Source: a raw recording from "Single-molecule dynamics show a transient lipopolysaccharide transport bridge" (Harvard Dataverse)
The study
The authors label one subunit at a time (LptA, B, C, D or E) of the machine that carries LPS from the inner to the outer membrane, and film it by TIRF microscopy, which lights only the side of each cell next to the coverslip. The bacteria are inferred to be live Escherichia coli.

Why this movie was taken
It is one of several recordings of LptB, the cytoplasmic ATPase of the inner-membrane complex, made with an LPS-synthesis (LpxC) inhibitor and without it. This one is treated; compound, dose and duration are unknown. Subunit and treatment are inferred from file names. Grey is labelled LptB (tag and dye unknown); cell outlines are not shown. Frames are 0.50 s apart, 0 to 74.8 s, the first 150 of 400. A spot-rich 30.7 µm square was cropped and enlarged to 0.080 µm per pixel, lightly smoothed and background-subtracted, with fixed contrast; the brightest objects saturate. No stimulus is recorded, and bleaching and drift are not corrected. Spots can also vanish by bleaching, blinking or leaving the lit zone; some may be dye on the glass. Brightness and spot counts cannot be compared between movies.

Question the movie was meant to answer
How do LptB spots behave, and how long do they last in one place, when LPS synthesis is inhibited?

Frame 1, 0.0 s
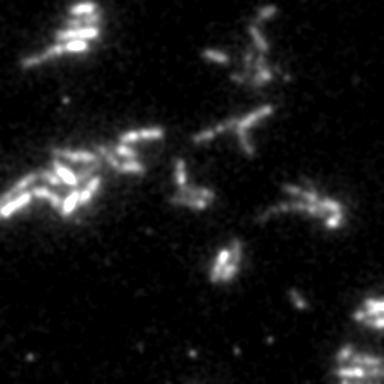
LptB is the ATPase that powers LPS export in these rod-shaped bacteria, inferred to be E. coli. From other work, two LptB copies sit on the cytoplasmic face of the inner membrane beneath LptF and LptG, with LptC alongside. ATP binding probably triggers the step that squeezes LPS out of the membrane, and hydrolysis resets the pump (PMC6703430); LPS then passes onto a periplasmic bridge of LptA leading to LptD and LptE in the outer membrane. An assembled bridge ties the inner-membrane complex to a partner in an outer membrane whose proteins barely diffuse (PMC11912417), so LptB held in one place could report a connected machine, while a mobile LptB could be in an unbridged complex or free of the membrane. LpxC catalyses the committed step of lipid A synthesis. Blocking it starves the machine of substrate, and in other work it also led to loss of LptA and LptD (PMC8727689); the movie asks whether LptB then still dwells in place.

At this first moment labelled LptB fills rods about 2 to 4 µm long, many in clumps, as a nearly continuous signal with brighter stretches, not as separate spots. Many overlapping molecules, or molecules moving too fast to register as spots within one exposure, would both look like this. Signal differs widely between neighbouring cells, perhaps through labelling, expression or contact with the lit zone. The few isolated dim spots away from any rod are probably dye on the glass. One frame cannot show mobility.

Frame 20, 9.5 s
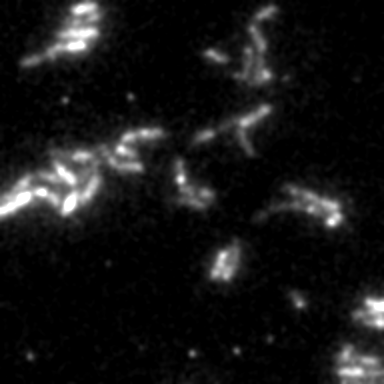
LptB is being redistributed within cells that themselves stay put, and it appears as a mixture of shifting and lingering signal. In the short upright rod beside the small central clump, LptB is drawn out at 3.0 s, but by 5.0 s it is a compact focus near the clump-facing end, which remains through 9.5 s. That is at least 4.5 s in one place, compatible with complexes held by a bridge, though overlapping molecules or exchange at a favoured site could look the same. A focus in a neighbouring clump brightens only by 8.0 s. Elsewhere, the strong focus in the compact lower clump weakens into a more even distribution, and beads along a thin rod fade. Diffusion in the inner membrane could do this within seconds, but so could bleaching.

Off-cell spots hold position, so drift does not explain these changes. One appears by 1.5 s and stays, probably dye on the glass, showing that persistence alone does not prove a bridge.

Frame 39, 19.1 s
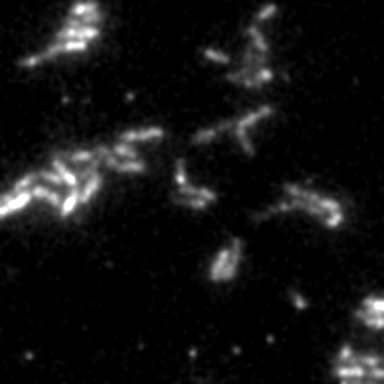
LptB now shows both brief and long stays at particular sites, as expected if some molecules move along the membrane while others are held or repeatedly exchanged. In the short upright rod, the focus seen since 5.0 s is still in place at 19.1 s, extending its stay to about 14 s. A bridge to the outer membrane could hold complexes there, but several overlapping molecules replacing one another would look the same.

Just below the large clump's upper rod, the focus that brightened at about 7 s stays bright and fixed until 14.1 s and then drops within about half a second, a stay of about 7 s. So sharp an end suggests that one or very few labelled molecules left, were released or bleached, where a dispersing crowd would fade more slowly. Other foci are far shorter. In a curved cell of the clump LptB is concentrated for about 2 s around 11 s, and a focus at a rod tip at 16.1 s lasts only about half a second. Chance crowding of mobile LptB, brief capture or blinking could explain these. Whether inhibition shortens stays cannot be judged from this movie alone.

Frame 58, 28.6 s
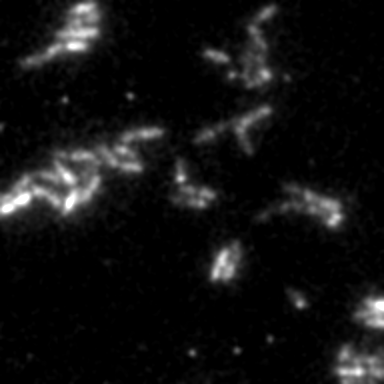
LptB keeps its long stay at one site but loses part of its signal there in a single step, while elsewhere an accumulation travels along a cell. In the short upright rod, the focus at the clump-facing end drops by about a quarter between 23.1 and 23.6 s and then holds at the lower level through 28.6 s, stretching occupancy to about 23 s. A sudden loss comparable to one off-cell dye spot suggests that one or very few molecules bleached or were released while at least one more stayed, which argues against a freely exchanging crowd as the whole explanation.

In the thin rod projecting from the upper-left clump, a local excess of LptB shifts about 0.7 µm toward the free tip, reaching it by 21.6 s. It has faded by about 24 s, leaving LptB spread along the cell. This shift is the clearest sign so far of LptB moving along the membrane; its end could be diffusion away or bleaching. Beside the clump at upper right, a diffuse arm gains a small focus from about 22 s, still present at 28.6 s, perhaps a capture of 6 s or more.

One off-cell spot falls to a faint remnant between 19.1 and 20.6 s while others stay fixed, so a spot, probably dye on glass, can end by bleaching, blinking or detachment without any bridge breaking.

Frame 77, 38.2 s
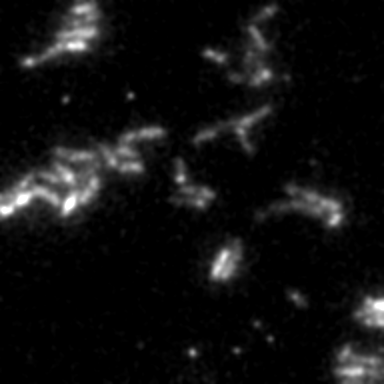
LptB becomes concentrated again at a site it had largely left, and another long-held focus ends abruptly. In the thin rod projecting from the upper-left clump, signal is spread along the cell through 33.2 s, then gathers at the free tip by 34.2 s and is still a distinct focus at 38.2 s. Bleaching may have contributed to the earlier loss but cannot explain this return. Arrival of mobile LptB is the likelier cause, with capture or chance crowding at the pole, though dye recovering from a dark state or the tip settling deeper into the lit zone could look similar.

In the small isolated cell at lower right, the focus at the lower end has held steady since the start and disappears between 35.7 and 36.2 s, a fixed stay of at least 36 s. The cell's total signal falls by about a third at the same moment, so the loss is not simply LptB spreading out within view; bleaching or blinking of one or a few dyes, or a molecule leaving the lit zone, fits better. A weaker, shifting maximum toward the opposite end by 38.2 s is probably a mobile remainder. The short upright rod keeps its focus, extending that site's occupancy to about 33 s.

An off-cell spot appears within half a second at about 36 s and stays, so dye reaching the glass, or lighting up on it, can imitate a long capture.

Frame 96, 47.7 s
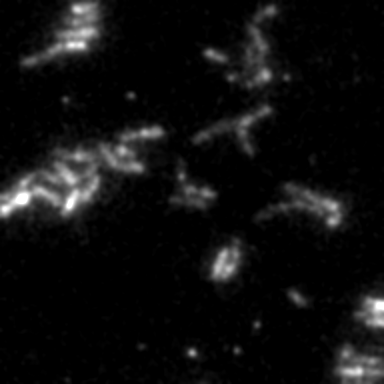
LptB largely leaves, or goes dark at, the site it has held longest, while briefer accumulations form and disperse elsewhere. In the short upright rod, the focus at the clump-facing end is clear until about 41.7 s, falls by 43.2 s, and by 47.7 s only a small, dim maximum remains. The well-defined focus therefore lasted about 38 s from its tightening near the start. LptB signal along the rest of this rod falls by nearly half over the same few seconds. Losing the last held molecules would explain the focus, but a fall along the whole rod also fits bleaching of several dyes or the cell lifting slightly out of the lit zone, so the dimming need not mean that bridges came apart.

In a rod along the upper-left edge of the large clump, LptB gathers at one end by 39.7 s, stays through about 45 s and has largely dispersed by 47.7 s, perhaps a capture of about 6 s or chance crowding. The thin rod's tip focus is lost between 44.2 and 44.7 s after about 10 s, during which it wandered a little along the cell, so that return was temporary and loosely confined at most.

An off-cell spot vanishes between 39.7 and 41.2 s, again showing that dye loss alone can end an apparent stay.

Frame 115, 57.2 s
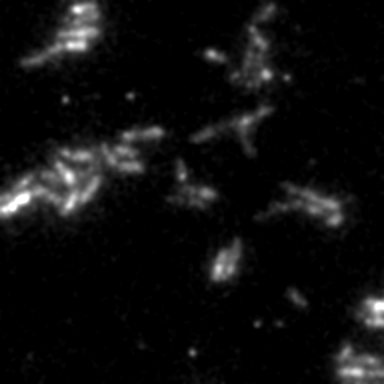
LptB signal builds up again near its longest-occupied site, but not clearly at the same spot. In the short upright rod, the clump-facing end is weak through about 53 s, strengthens from about 54 s and is clear at 57.2 s, with signal also returning along the rod. Permanent bleaching cannot explain this rise. The new maximum lies about 0.2 µm further in along the cell than the original focus, so it is probably a different accumulation of LptB and not the return of the first complex. Arrival of mobile LptB would fit, but the rod dims and recovers as a whole, so closer contact with the glass, or dye recovery, is about as likely.

In the compact lower clump, one cell develops two separate LptB foci at about 49 to 52 s. The upper one vanishes between 51.7 and 52.2 s, a stay of under 3 s with an abrupt end, as expected for bleaching, blinking or release of very few molecules.

In the rod at the upper-right end of the large clump, LptB starts mostly at the outer end, becomes more even by 52.2 s, and forms a sharp inner-end focus at about 55.3 to 56.3 s that is weaker by 57.2 s, fitting diffusion with brief capture or crowding.

One off-cell spot falls to a faint remnant between 50.7 and 52.2 s and another appears by 57.2 s, so dye on or reaching the glass can mimic both endings and arrivals.

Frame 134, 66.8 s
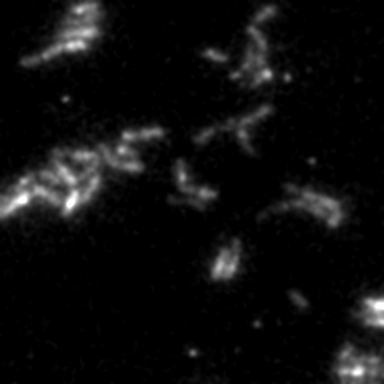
LptB is gathering in some cells and evening out in others, and total cell signal is nearly flat over these seconds, so most of the change is local. The strongest gathering is in the lower-right edge clump, where LptB condenses at one end of a rod by 58.3 s, holds there as a bright focus to 65.8 s, and then weakens. This stay of about 7.5 s could be capture by a bridge, but the focus saturates, so how many molecules it holds is unknown.

In the lowest rod of the large clump, LptB strengthens by 60.2 s and remains prominent through 66.8 s. Between about 62 and 65.3 s it resolves at times into two maxima along the cell, so this accumulation probably contains several molecules and not one bridged complex. The slanted rod above it loses its bright inner stretch and, apart from a focus near its upper end at about 64 to 65.5 s, becomes more even, consistent with diffusion plus some bleaching.

The short upright rod keeps LptB near its clump-facing end, but still slightly inward of the original focus and extended along the cell. This fits repeated gathering near one end better than one unbroken stay.

One off-cell spot disappears between 60.2 and 62.2 s, and a faint one is clearer by 66.8 s, so blinking or dye arriving on the glass still complicates the apparent lifetimes.

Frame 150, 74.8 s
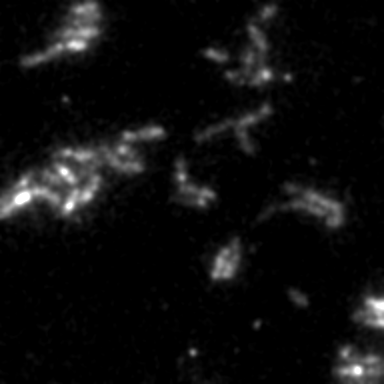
LptB keeps redistributing within cells, with some accumulations lasting several seconds despite the inhibitor. In the slanted rod of the large clump, whose signal had evened out, LptB gathers toward the upper end abruptly at 67.8 s, close to where it had briefly gathered a few seconds before, and stays concentrated there through 74.8 s. A stay of at least 7 s could mean capture by an outer-membrane bridge, but crowding or exchange of mobile complexes would look the same. In the lower-right edge clump, the lost focus re-forms at the same end by about 70.5 s and remains to the end. The lowest rod loses much of its extended signal, leaving a compact focus at its lower end, probably through a mixture of diffusion and bleaching.

The short upright rod again has a distinct LptB maximum near its clump-facing end, slightly inward of the first focus; this is a cell end that LptB favours intermittently, not a measured single-molecule lifetime.

An off-cell spot dims by about 69 s without quite disappearing and brightens again at the same place by 73.3 s, suggesting unsteady dye emission or a second dye at the same place. Long and short stays therefore coexist under treatment, but whether inhibition changes their balance needs comparison with untreated recordings and sparser labelling.

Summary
LptB is the ATPase that drives LPS out of the inner membrane. From other work, its complex sends LPS over an LptA bridge to LptD and LptE, and an assembled bridge should restrain LptB's movement. In this treated movie the cells stay put, and most LptB is a nearly continuous signal along them, from which foci form and disperse. Some foci are long and end abruptly. In the small isolated cell at lower right, one holds from the start to 35.7 s and is gone by 36.2 s. In the short upright rod, a focus tightens by 5.0 s, loses about a quarter of its signal at 23.6 s and most of the rest at about 42 to 43 s; a weaker maximum builds from about 54 s, some 0.2 µm further in, while the whole rod brightens, so it need not be the same site refilled. Others show movement: in the thin rod at upper left, LptB reaches the tip by 21.6 s after shifting about 0.7 µm, spreads, and regains a tip focus from 34.2 to 44.2 s. In the slanted rod of the large clump, LptB concentrates toward the upper end from 67.8 to 74.8 s. Mobile LptB with temporary capture would explain this, but crowding, blinking and cell contact with the glass could contribute, and bleaching certainly matters: cell signal falls by about a third.

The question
The movie answers partly. Under treatment, most LptB is not in lasting spots. Of the foci that form, some last from about half a second to under 3 s (around 11, 16.1 and 50 s), others about 6 to 10 s (7.0 to 14.1 s, 39.7 to 45 s, 34.2 to 44.2 s, 58.3 to 65.8 s), and two last about 36 to 38 s. Most are site-occupancy times because crowded molecules can replace one another. The foci that end in sharp steps probably hold one or very few labelled molecules, and their ends may be bleaching, so these are lower limits on dwelling. Off-cell spots, probably dye on the glass, also persist, vanish and appear, so neither a stay nor its end identifies a bridge. This movie alone cannot show what inhibition changes, but the sibling recordings hint at it. LptB fills cells smoothly in all four treated recordings and is visibly speckled in the two untreated ones: momentary brightness within cells departs from its own time average by about 18 to 22% with inhibitor and 47 to 49% without. Fewer stationary complexes under inhibition would fit, as would other work in which blocking LpxC led to loss of LptA and LptD (PMC8727689), but denser labelling would also smooth the signal. Sparser labelling, tracking and a bleaching control are needed.

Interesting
First, LptB repeatedly returns to particular cell ends. The slanted rod's upper end (about 64 to 65.5 s, then 67.8 s onward) and a rod in the lower-right edge clump (58.3 to 65.8 s, then from about 70.5 s) could be favoured bridge sites, poles or places where cells overlap. Recurrence is fairly certain, its cause is not. Membrane and LptD co-labelling, plus a freely diffusing inner-membrane protein as control, would test this.

Second, LptB signal stays bright at the base of the upper-right clump in every frame, with almost no net loss while cell signal overall falls by a third. This could be a cluster renewed by steady exchange, a bleach-resistant speck, or a cell lying close to the glass. I am sure of the persistence, but not that it is LptB held by bridges. Photobleaching the spot and watching recovery would separate retention from exchange.

Third, neighbouring cells keep unequal LptB signal throughout. This might reflect different LptB abundance and therefore export capacity, but labelling or cell height is as likely. Comparing TIRF with whole-cell fluorescence and an independent LptB measurement would decide.

